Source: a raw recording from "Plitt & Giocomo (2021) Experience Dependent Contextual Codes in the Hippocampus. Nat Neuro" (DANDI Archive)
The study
Head-fixed mice run virtual linear tracks whose appearance is blended between two extremes (morph 0 and 1), while hippocampal CA1 is imaged through a cannula. It asks how prior experience shapes CA1 representation of position and context. Groups differ in which morphs they saw in training.

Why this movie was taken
One of many sessions in that collection; this excerpt was not chosen for its content. Awake male R3 (CaMKII-cre, rare morph group, trained largely on the extremes) runs for rewards. Excitatory neurons express GCaMP6f (AAV-PHP.eB, Cre-dependent), brighter when calcium rises. Left: fluorescence in the CA1 pyramidal cell layer. Right: same field, rise above each pixel's clip median divided by local noise; fine speckle is noise. 140 frames over 44.95 s, about 0.32 s each (5 raw frames averaged, then smoothed over neighbours), so fast events are blurred. Frames rigidly aligned; scale not recorded. Laps (all nominal morph 0): 115 ends 0.8 s; 116, 2.8-18.1 s; 117, 20.0-33.1 s; 118 from 34.9 s. Rewards: 11.6, 25.7, 44.2 s. Near-stops around 10-14 s and 26-28 s; slow again at the end. Licking: 10.3-14.5, 17.1-17.3, 25.0-28.7, 40.5-45.0 s.

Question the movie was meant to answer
Which parts of the field change in fluorescence, when, and is there any relation to laps, position, running or reward?

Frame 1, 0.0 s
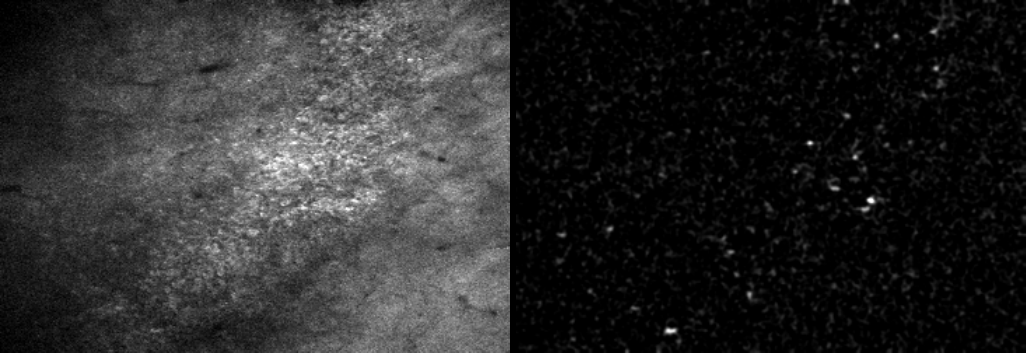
The excitatory pyramidal neurons of hippocampal CA1 are in view, their cell bodies packed into a thin, curved sheet. The imaging plane probably cuts this sheet obliquely, so densely grained somata form a diagonal band, flanked by smoother neuropil, probably the dendrites and axons of stratum oriens or radiatum. Dark streaks are likely blood vessels, which exclude the indicator. When a pyramidal cell fires, especially in bursts, calcium enters through voltage-gated channels and GCaMP6f brightens, then fades over several hundred milliseconds. Resting brightness therefore mostly reflects expression and focus, while the rise above each pixel's median reports activity.

In other work, many CA1 cells fire at particular track positions, driven by CA3 and entorhinal input and kept sparse by inhibition; some also follow context or reward. With four laps sampled, all at nominal morph 0, this excerpt can test whether cells recur by position or reward, but not how they separate contexts.

The mouse is finishing lap 115, and the population is sparsely active: a few compact, roughly soma-sized spots stand out, including a bright one with a close neighbour along the band and another near its lower end, while most cells stay near baseline. These could be late-track place cells, but one frame shows neither their onset nor whether they will return.

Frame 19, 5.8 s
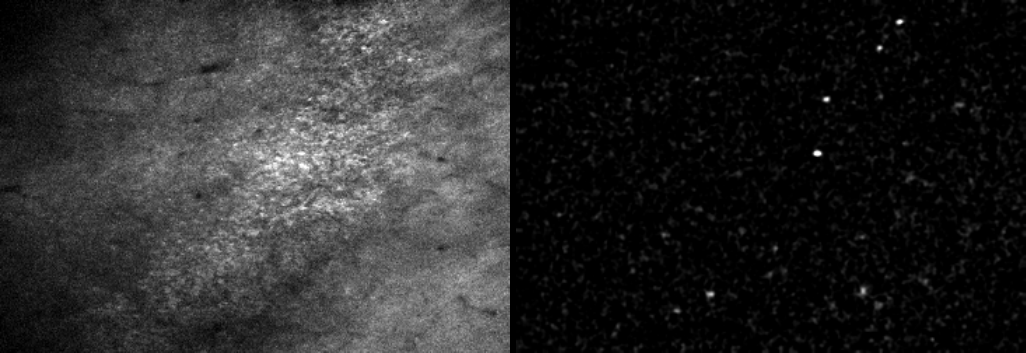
Different CA1 pyramidal cells take over as the mouse leaves lap 115 and starts lap 116, as expected if each fires for a restricted place or task phase. At 1.0 s the dim neighbour of the earlier bright cell has brightened while that cell has faded. Another set is active at 1.9 s, so firing continues between laps, including one strong transient at the lower end of the band. Near the lap start, at 2.9 s, almost all are quiet.

About two seconds into lap 116 (4.9 s), roughly ten cells are active together, nearly all in the upper half of the band. At least two were already weakly bright at 3.9 s. By 5.8 s most have faded, two remain visible, and another has joined. These may be early-track place cells. CA1 place cells usually show little anatomical ordering, so the grouping could be chance or shared input. Their return early in laps 117 and 118 would support a position code.

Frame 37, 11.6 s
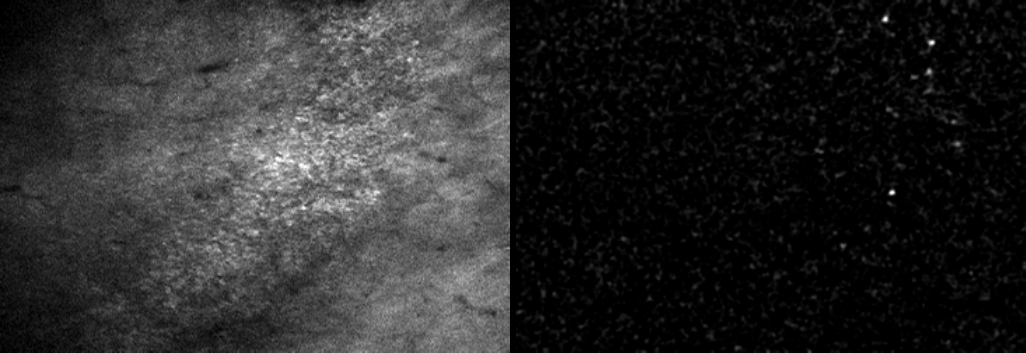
A changing succession of CA1 pyramidal cells fires through the middle of lap 116, then turnover slows as the mouse does. By 6.8 s a new set has replaced most of the cells active at 5.8 s. One upper-band cell strengthens by 7.8 s and is gone at 8.7 s, when a cell only faint earlier peaks and in turn fades. That is what place cells would do as the animal crosses their fields. Active cells now span the band, including its lower end, so the earlier upper-band grouping was not lasting.

The set at 9.7 s behaves differently: four of about five cells are still visible but mostly dimmer at 10.7 s, after near-stopping and licking begin, and one persists to 11.6 s. Lingering near one location could prolong their firing, but reward anticipation and slow calcium decay are alternatives. At reward only a few cells are active, with no population-wide surge, though it is too early to judge a reward response.

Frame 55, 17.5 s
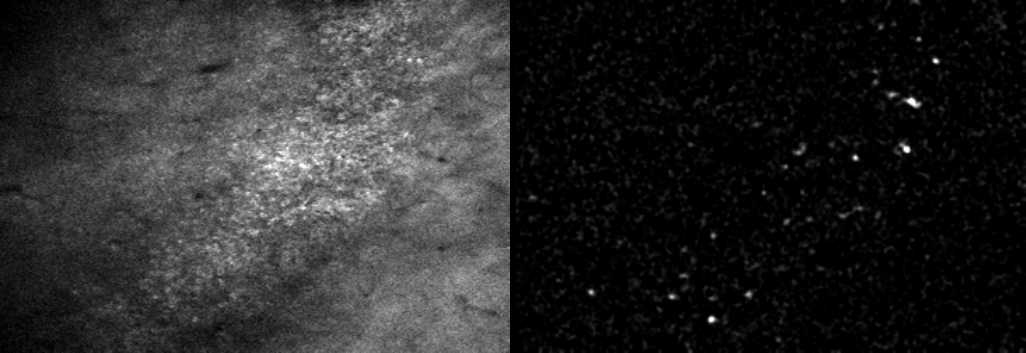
The CA1 network falls nearly silent while the mouse pauses and licks after reward, then re-engages as running resumes. By 12.6 s the brightest cells from reward delivery have faded; one faint cell has strengthened and another has appeared. At 13.6 s no cell stands out, though the mouse is still nearly stopped and licking. Simply staying in one place therefore does not sustain this firing, which weakens my earlier lingering explanation, and there is no broad reward response. In other work, place cells fire several times less in their fields during awake immobility than during running [PMC13400744], so the lull probably reflects immobility.

Recruitment then builds. One strong lower-band cell is on at 14.6 s, and a mid-band cell that fired on the approach to reward (9.4-11.0 s) fires again at 14.2-14.6 s, before the mouse has moved far. Several scattered cells follow at 15.5 s and a mid-band group at 16.5 s. By 17.5 s mostly different upper- and lower-band cells are active, although one lower-end cell persists and strengthens. This fits successive late-track fields, but speed is confounded with position. Only a few of the latest cells coincide with those active around the end of lap 115, so any repeat is so far partial.

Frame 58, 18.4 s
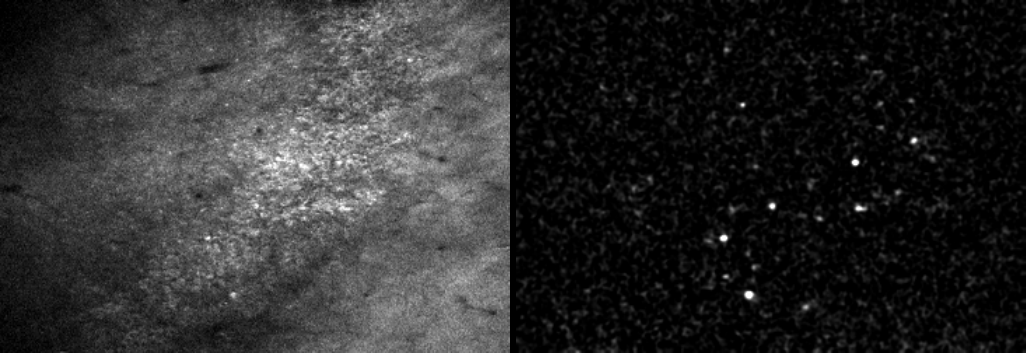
CA1 pyramidal cells that fired around the end of lap 115 fire again around the end of lap 116, so the late-track sequence is repeating cell for cell. At least six of the cells active at 18.1 s occupy the same places as cells active at 1.0 s, including a strong lower-end cell, an upper-band cell and a mid-band cell. That is far more overlap than chance alignment of such sparse activity would give, and it is what place cells, or cells tuned to the lap end, should do.

The relay is graded. The bright lower-end cell of 17.5 s has faded by 17.8 s, while the recurring neighbour there strengthens and stays bright past the lap's end. A mid-band cell also switches on by 17.8 s and outlasts the lap. A strong upper-band cell lasts until 18.1 s and is gone at 18.4 s. Activity carries across the boundary without a collapse or surge.

At mid-band, one signal elongates at 18.1 s, then becomes round again slightly displaced, while other cells hold position. Two abutting cells probably fired in turn, so neighbours need not share timing. With no reward or licking at the boundary, position, running or lap-end cues are likelier drivers, which two similar crossings cannot separate.

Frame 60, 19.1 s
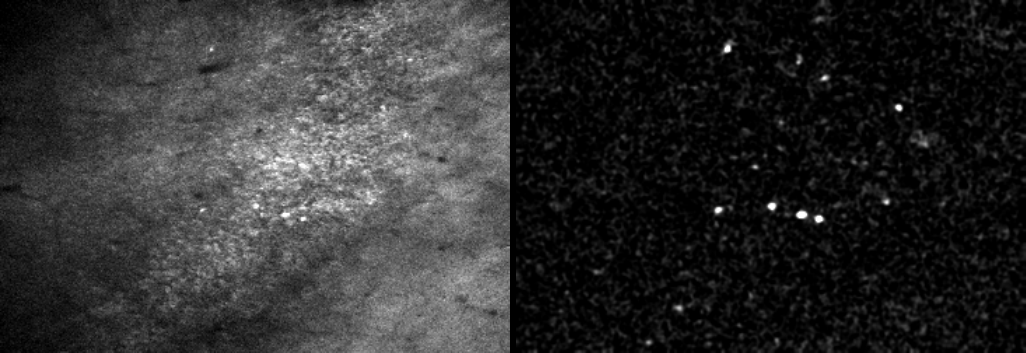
CA1 pyramidal cells turn over almost completely within about 0.7 s of the between-lap interval, and much of the incoming set is the one that fired after lap 115. The strong lower-end cell, its lower-band companion and the bright upper-band cell all dim by 18.8 s and are gone or nearly gone at 19.1 s, about as fast as GCaMP6f should decay once firing stops. Meanwhile, three mid-band cells form a row with staggered onsets: one is already bright at 18.4 s, one grows from faint, and their neighbour appears by 18.8 s. All three also fired at 1.0-2.6 s, at a similar interval after the lap's end. The row is therefore a repeated part of the sequence, although no lap is under way. A fourth cell nearby and one in the upper band strengthen by 19.1 s.

Unequal onsets and opposite changes elsewhere argue against a focus shift or one synchronous burst. A transient in neuropil beside a vessel, probably a displaced soma or a process, returns too, weak at 1.9-2.6 s and strong now.

The repeat is incomplete. A strong lower-end cell that fired about a second after lap 115 has no strong counterpart here, so individual cells join some crossings and miss others, as CA1 cells often do from lap to lap.

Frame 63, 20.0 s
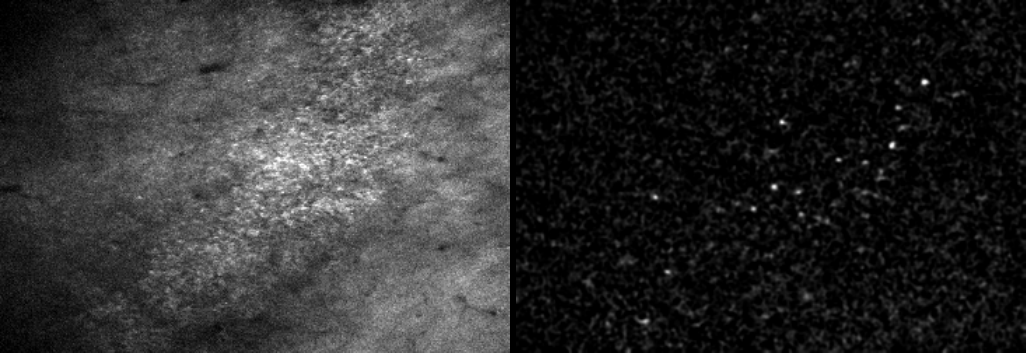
CA1 pyramidal activity thins as the mouse reaches the start of lap 117: the strong between-lap transients decay and only weaker ones replace them. The mid-band row goes out as unevenly as it came on. One cell dims by 19.4 s and is gone at 19.7 s, its neighbour at the row's end is then only faint, and the other two stay clear until 19.7 s before nearly vanishing. Separate decays suggest each cell stopped firing at its own time, which argues against a single shared shutdown. The upper-band cells and the transient beside the vessel also fade, the latter with a short extension that suggests a soma and its process.

Meanwhile two cells brighten at 19.4 s and dim by 20.0 s, when several others appear, mostly modest. The start of lap 116 was also quiet, though more completely, so low activity may belong to this track phase. If the upper-band group seen about two seconds into that lap codes position, it should return near 22 s at similar speed.

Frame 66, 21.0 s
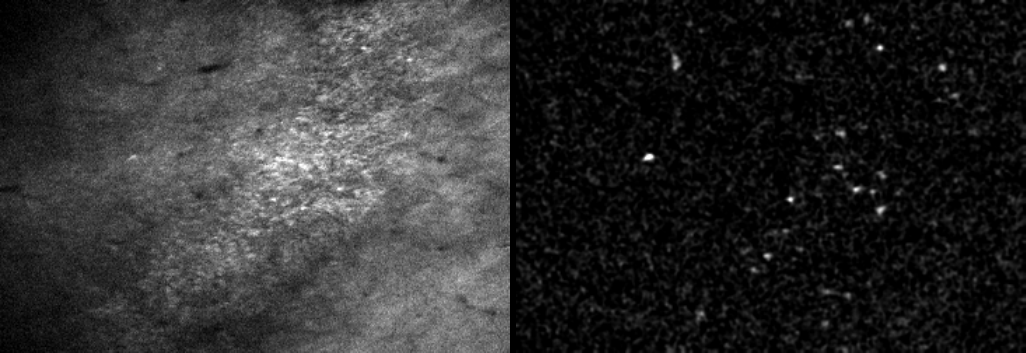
CA1 pyramidal cells replace most of the lap-start set within the first second of lap 117, as expected if the mouse is leaving one group of place fields and entering others. Several cells from 20.0 s hold to 20.4 s, including an upper-band cell and one at mid-band, but most are gone or very faint by 20.7 s. One mid-band cell switches on at 20.4 s, remains strong at 20.7 s and is weaker at 21.0 s, when several modestly active cells surround it and two upper-band cells are clear.

The strongest transient lies outside the cell layer. A short, oblique element in the neuropil appears at 20.4 s, peaks by about 20.7 s and still glows at 21.0 s, bright enough to see in the raw fluorescence. It is probably a displaced soma or a dendrite; its shape cannot settle which. A fainter, more diffuse neuropil signal grows later.

Only about one second of lap has passed, so the test of the upper-band group's return remains open.

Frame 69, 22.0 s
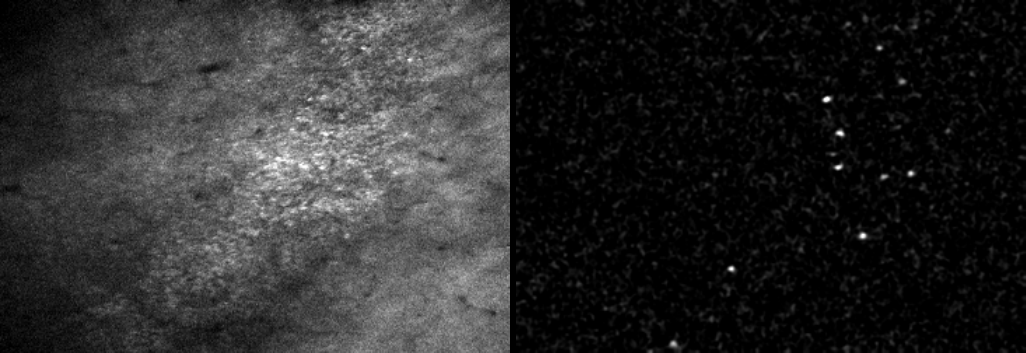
CA1 pyramidal cells that fired about two seconds into lap 116 fire again as the mouse reaches the same stretch of lap 117, so the earlier prediction holds. At 21.7 s, with the mouse near 90 cm, eleven of the fourteen cells detected at 4.9 s, also near 90 cm, are active again in the same places, and the two population patterns match far better than shifted versions of them do. This is direct support for a code of track position or elapsed lap time. Speeds were similar on both laps, so those two cannot yet be separated. The grouping in the upper half of the band recurs because the same cells recur.

Their timing is staggered. Two cells in the upper half, faint at 21.0 s, fire strongly at 21.3 and 21.7 s and are weaker by 22.0 s. A neighbour follows a similar course, and a mid-band cell fades out after 21.7 s, whereas an upper-band cell comes on at 21.7 s and strengthens. That is expected of overlapping fields of differing extent.

The oblique neuropil element, in contrast, is almost gone by 21.3 s and had no counterpart in lap 116. Such a quick loss would suit a thin dendrite, which clears calcium fast, but a displaced soma remains possible.

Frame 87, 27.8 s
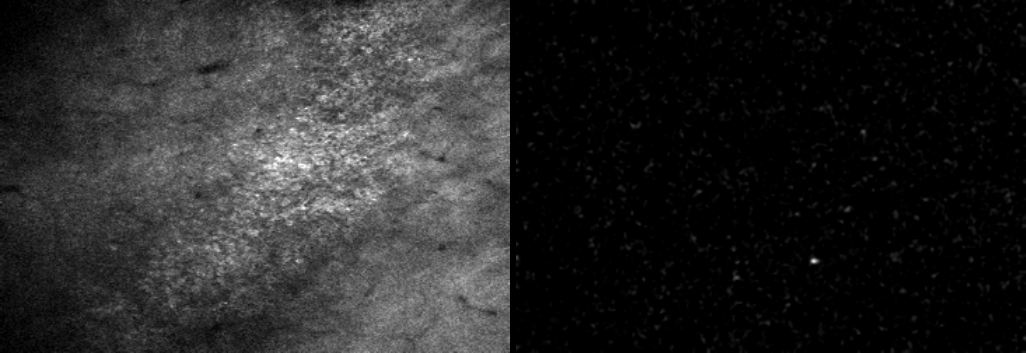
CA1 pyramidal cells keep following the lap 116 sequence until the mouse slows, then depart from it and fall nearly silent in the pause after reward. The early-lap set is almost gone by 23.0 s, leaving one strong upper-band cell that also fired at this stretch of lap 116. The scattered set at 23.6-24.3 s again includes lap 116 cells. From about 24.6 s, as the mouse stops near 250 cm, roughly 100 cm short of its previous stop, a mainly lower-band set without an evident lap 116 counterpart takes over. Some of these cells were on before licking began at 25.0 s.

Two persist just after reward (25.9 s), when a strong upper-band pair is on. The pair rises within about a frame of reward and lasts to 27.5 s despite near-stopping, and another lower-band cell joins at 26.8 s. GCaMP6f should decay substantially in a second, so the pair probably kept firing or fired again. A field at this stopping place, reward-related firing or immobility bursts, such as those during sharp-wave ripples, are possible; frames this slow cannot separate them. Streaky elements at the upper neuropil edge, probably processes, light at 26.5-27.2 s.

By 27.8 s only the late lower-band cell remains, weaker. Two pauses now end in near-silence while licking continues, strengthening the immobility explanation, though reward consumption remains confounded.

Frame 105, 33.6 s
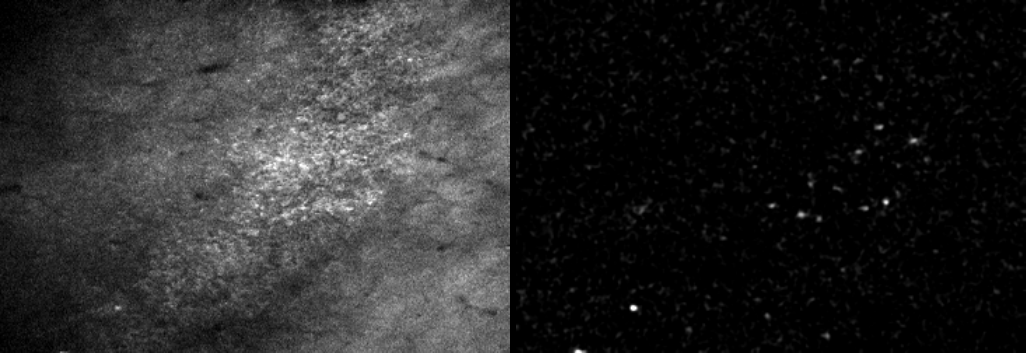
CA1 pyramidal cells restart in the order they used after the previous reward, although the mouse is now about 90 cm earlier on the track. A mid-band cell fires strongly from 28.1 to 28.8 s while licking continues. At 28.8-29.4 s three cells that fired around reward, and then fell silent in the pause, fire again before the mouse has moved more than a few centimetres. Place was the same throughout, so movement, probably through theta-paced input, gates whether such cells can fire.

Recruitment then builds, and at 30.7-31.4 s several cells, including a mid-band group, are those active at 15.8-16.8 s. The best match pairs about 400 cm in lap 116 with about 310 cm now, yet in both the mouse is some 55-60 cm beyond where it was rewarded. These cells probably follow distance or time from reward or from running onset, as goal-referenced CA1 cells do in other work [PMC12229891]. A few cells keep to position instead: one that fired at about 295-340 cm before the first reward fires again near 310 cm.

By 32.0-33.3 s the cells from the end of lap 115 return, so the sequence rejoins the track-end pattern. A lower-end cell among them stays bright past the lap's end. A spot at the field's edge at 33.3-33.6 s also fired after laps 115 and 116, so it is probably a cell.

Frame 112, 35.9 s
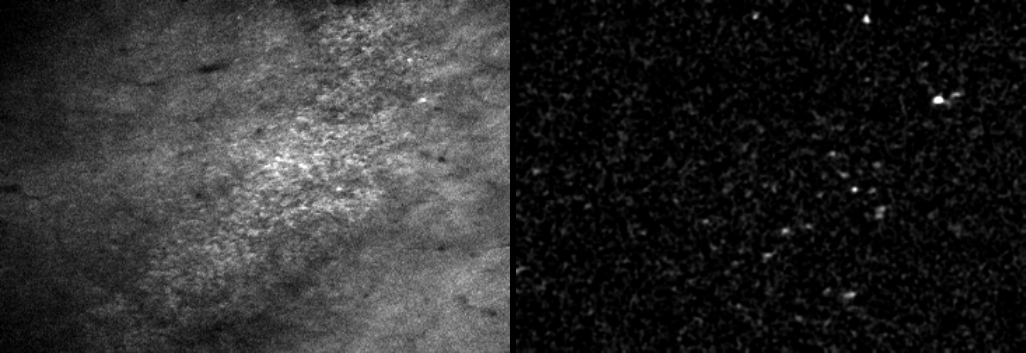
CA1 pyramidal cells hand over across a third lap boundary largely with the same cells, in the same order. The lower-end cell seen after lap end is nearly gone by 34.0 s. Mid-band cells strengthen, and about half of those active at 34.0-34.3 s also fired at 19.1 s, among them the mid-band row; part of that row fired after lap 115 too. Cell-for-cell repetition over three crossings rules out chance grouping. With no reward or licking here, it favours a representation of the boundary or its cues, though running at similar speed remains a possible driver. By 34.9 s most mid-band cells have dimmed, while other cells, chiefly in the upper band, fire. Only a few remain at 35.2 s, so the thinning near lap start repeats as well.

New early-lap firing then starts. A cell on the band's outer flank, barely detectable at 35.2 s, is strong by 35.9 s with a short extension, probably a process. It was weakly active at the same stage of laps 116 and 117 (3.9-4.2 and 20.4-20.7 s), so its timing is stable while its response grows. One mid-band cell persists from 35.2 s and had also fired early in lap 117. The two-second test of the upper-band group is still ahead.

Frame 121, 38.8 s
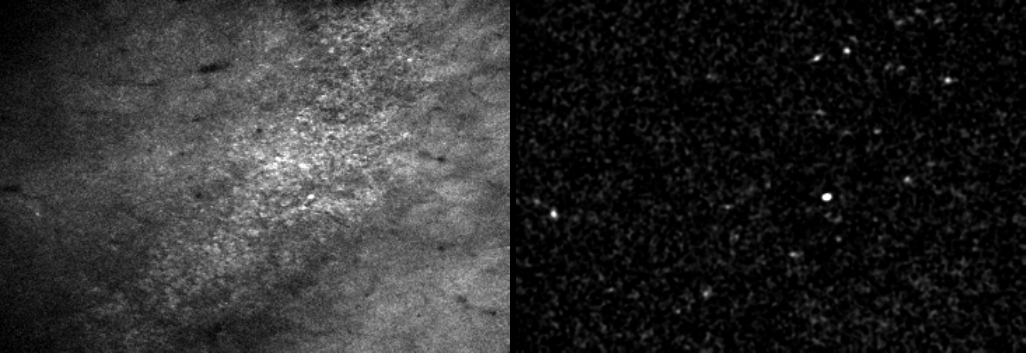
CA1 pyramidal cells from the early part of laps 116 and 117 fire again two seconds into lap 118, so the pending test favours a repeating position or lap-time code. At 36.9 s, with the mouse again near 95 cm, eight of the fourteen cells detected at 4.9 s are active, and most of these also fired at 21.7-22.0 s. Their strengths vary: one upper-band cell that was weak in the earlier laps is strong now, and some strong ones are weaker. Identity of the cells is thus stable while response size is not.

Firing then passes on in short, overlapping turns, with no licking. That upper-band cell fires from 36.9 to 37.5 s, another peaks at 37.5-37.8 s, and a third grows from faint to strong by 38.2 s as lower-band cells join. A mid-band cell silent at 38.2 s appears at 38.5 s and dominates by 38.8 s, bright enough to show in raw fluorescence. It also fired at 6.5-7.1 s and 23.6-24.3 s. On each lap the mouse was somewhere between about 190 and 245 cm, so this cell behaves like a place cell, probably bursting as the animal enters its field. A separate neuropil transient is probably a process or displaced soma.

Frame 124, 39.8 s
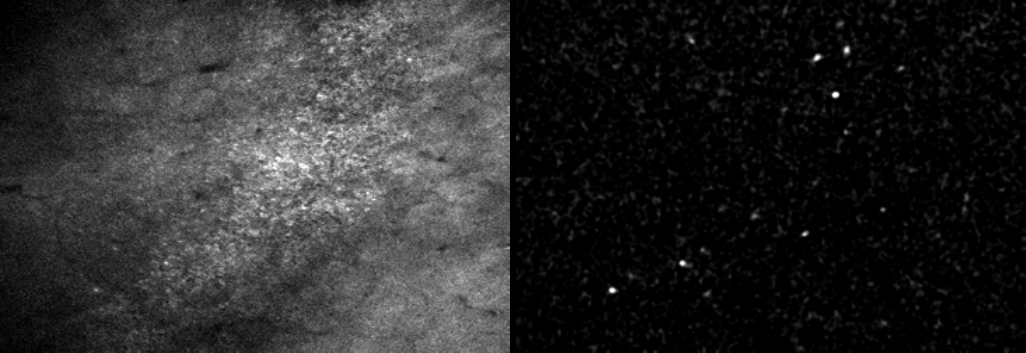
CA1 pyramidal cells keep relaying activity about four to five seconds into lap 118, again reusing lap 116 cells at the same track positions, while the mouse begins to slow. The dominant mid-band cell stays strong at 39.1 s, is dim at 39.5 s and gone by 39.8 s, so its firing was probably a brief burst followed by GCaMP6f decay. Two upper-band cells, already on at 38.8 s, peak at 39.1-39.5 s and then weaken, while another nearby switches on at 39.5 s and strengthens as they fade. One lower-end cell rises from 39.1 s, and a second grows from faint to strong at 39.8 s.

One of the upper-band cells and one of the lower-end cells also fired together around 7.1-8.1 s, when the mouse ran through about the same place (roughly 230-270 cm) faster, well before licking or reward. Position, rather than reward approach or licking, is therefore the simplest driver of these two; the other cells recruited here may differ.

Roughly a dozen elements are active at the peak, but only about half that number are clear at the end. The separate neuropil transient lasts through 39.5 s, then vanishes within one frame.

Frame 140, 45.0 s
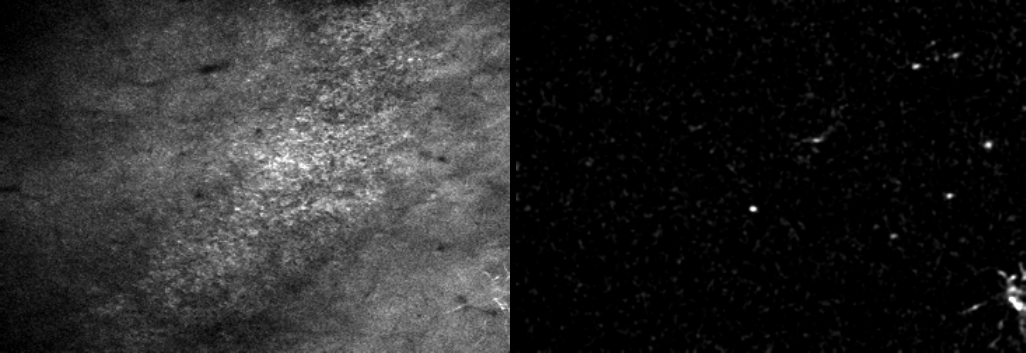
CA1 pyramidal firing thins as the mouse slows and starts licking, then rebuilds before reward although running is slower still. Mean speed falls to about 14 cm/s over 40-42 s, and clear cells drop to three at 40.7 s and one at 41.1 s. Over 42-44 s speed averages only 7 cm/s, yet about a dozen scattered cells are active at 43.0 s. Speed alone therefore does not set how many cells fire; the new position, near 300 cm, or reward anticipation could bring in this set. At 44.0 s a strong mid-band cell leads a partly different one. That cell and one on the outer flank remain at 45.0 s, so reward again brings no population-wide surge. The recording ends too soon to test for a third post-reward silence.

The largest event comes last. A branched structure in the flanking neuropil, not evident at 44.0 s, appears at 44.3 s, within about a frame of reward, and is still brightening at 45.0 s, when it shows clearly in raw fluorescence. Its branches light together. It is probably one neuron's dendrites during strong burst or plateau firing, though astrocyte-like branching leaves glial expression possible. A separate thin process lights at mid-band. Other cells hold position, arguing against refocusing. Streaky processes also lit about a second after the previous reward, but elsewhere, so a reward link remains a guess.

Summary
Excitatory CA1 pyramidal cells fire in sparse, overlapping turns, each brightening with GCaMP6f as calcium enters, then fading once firing stops. Up to about twenty cells are clearly active at once, and the set turns over within a second or two. Much of the sequence repeats cell for cell. Early-lap cells return in laps 116, 117 and 118 (4.9, 21.7, 36.9 s). Track-end and between-lap cells return at all three boundaries (0-2.6, 17.8-19.7, 32.0-34.6 s). Activity thins near lap starts (2.9, 20.0, 35.2 s). After the first two rewards it falls nearly silent during the pause (13.6, 27.8 s), then rebuilds with running (14.6-17.5, 28.8-32.7 s), probably as theta-paced input resumes. In lap 118 it thins as the mouse slows and starts licking (40.7-42.4 s) and rebuilds by 43.0 s. Neuropil elements also light briefly, the largest being a branched structure from 44.3 s.

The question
Yes, in part. Changes are mostly soma-sized and scattered through the cell layer, with a few in flanking neuropil. The strongest relation is to position: eleven of fourteen cells at 4.9 s return at 21.7 s, both near 90 cm, and eight return at 36.9 s, near 95 cm, far above chance. A mid-band cell fires on all three laps at about 190-245 cm. Similar running leaves elapsed time as an alternative early in the lap. A second relation is to reward or restart: cells active at 15.8-16.8 s return at 30.7-31.4 s, about 90 cm earlier on the track but a similar distance past reward, while a few others keep to position. CA1 is known to carry both references [PMC12229899, PMC12229891]. Running is a third factor: three cells active around the second reward fall silent in the pause and refire at nearly the same place as the mouse restarts. Speed is not the whole account, since firing rebuilds at 43.0 s in a slow mouse. No population-wide surge follows reward (11.6, 25.9, 45.0 s). Context coding cannot be tested, since all laps are morph 0.

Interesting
The branched structure near a probable vessel is not evident at 44.0 s, appears by 44.3 s and is still brightening at 45.0 s, just after reward. It could be one neuron's dendrites during plateau firing, or an astrocyte expressing GCaMP off target. I am unsure which. Longer recording would show its decay; post hoc glial staining or a volume stack would show its identity.

Firing between laps repeats the same cells in a similar order, including a mid-band row and a neuropil element beside a vessel. CA1 probably represents the boundary as part of the task. My confidence in the repetition is high, and in its cause moderate; varying the interval's length or cues would test this.

After reward, the restart set appears tied to reward or running onset rather than to track position. It rests on two laps, so my confidence is moderate. Many laps with rewards at different places, plus unrewarded stops, would separate reward from restart.

The oblique neuropil element flashes once, at 20.4-21.3 s, without return, whereas many cell-layer transients recur. It may be a dendrite or displaced soma with unreliable tuning. My confidence is low; sparse labelling and faster imaging of soma and dendrites together would help.

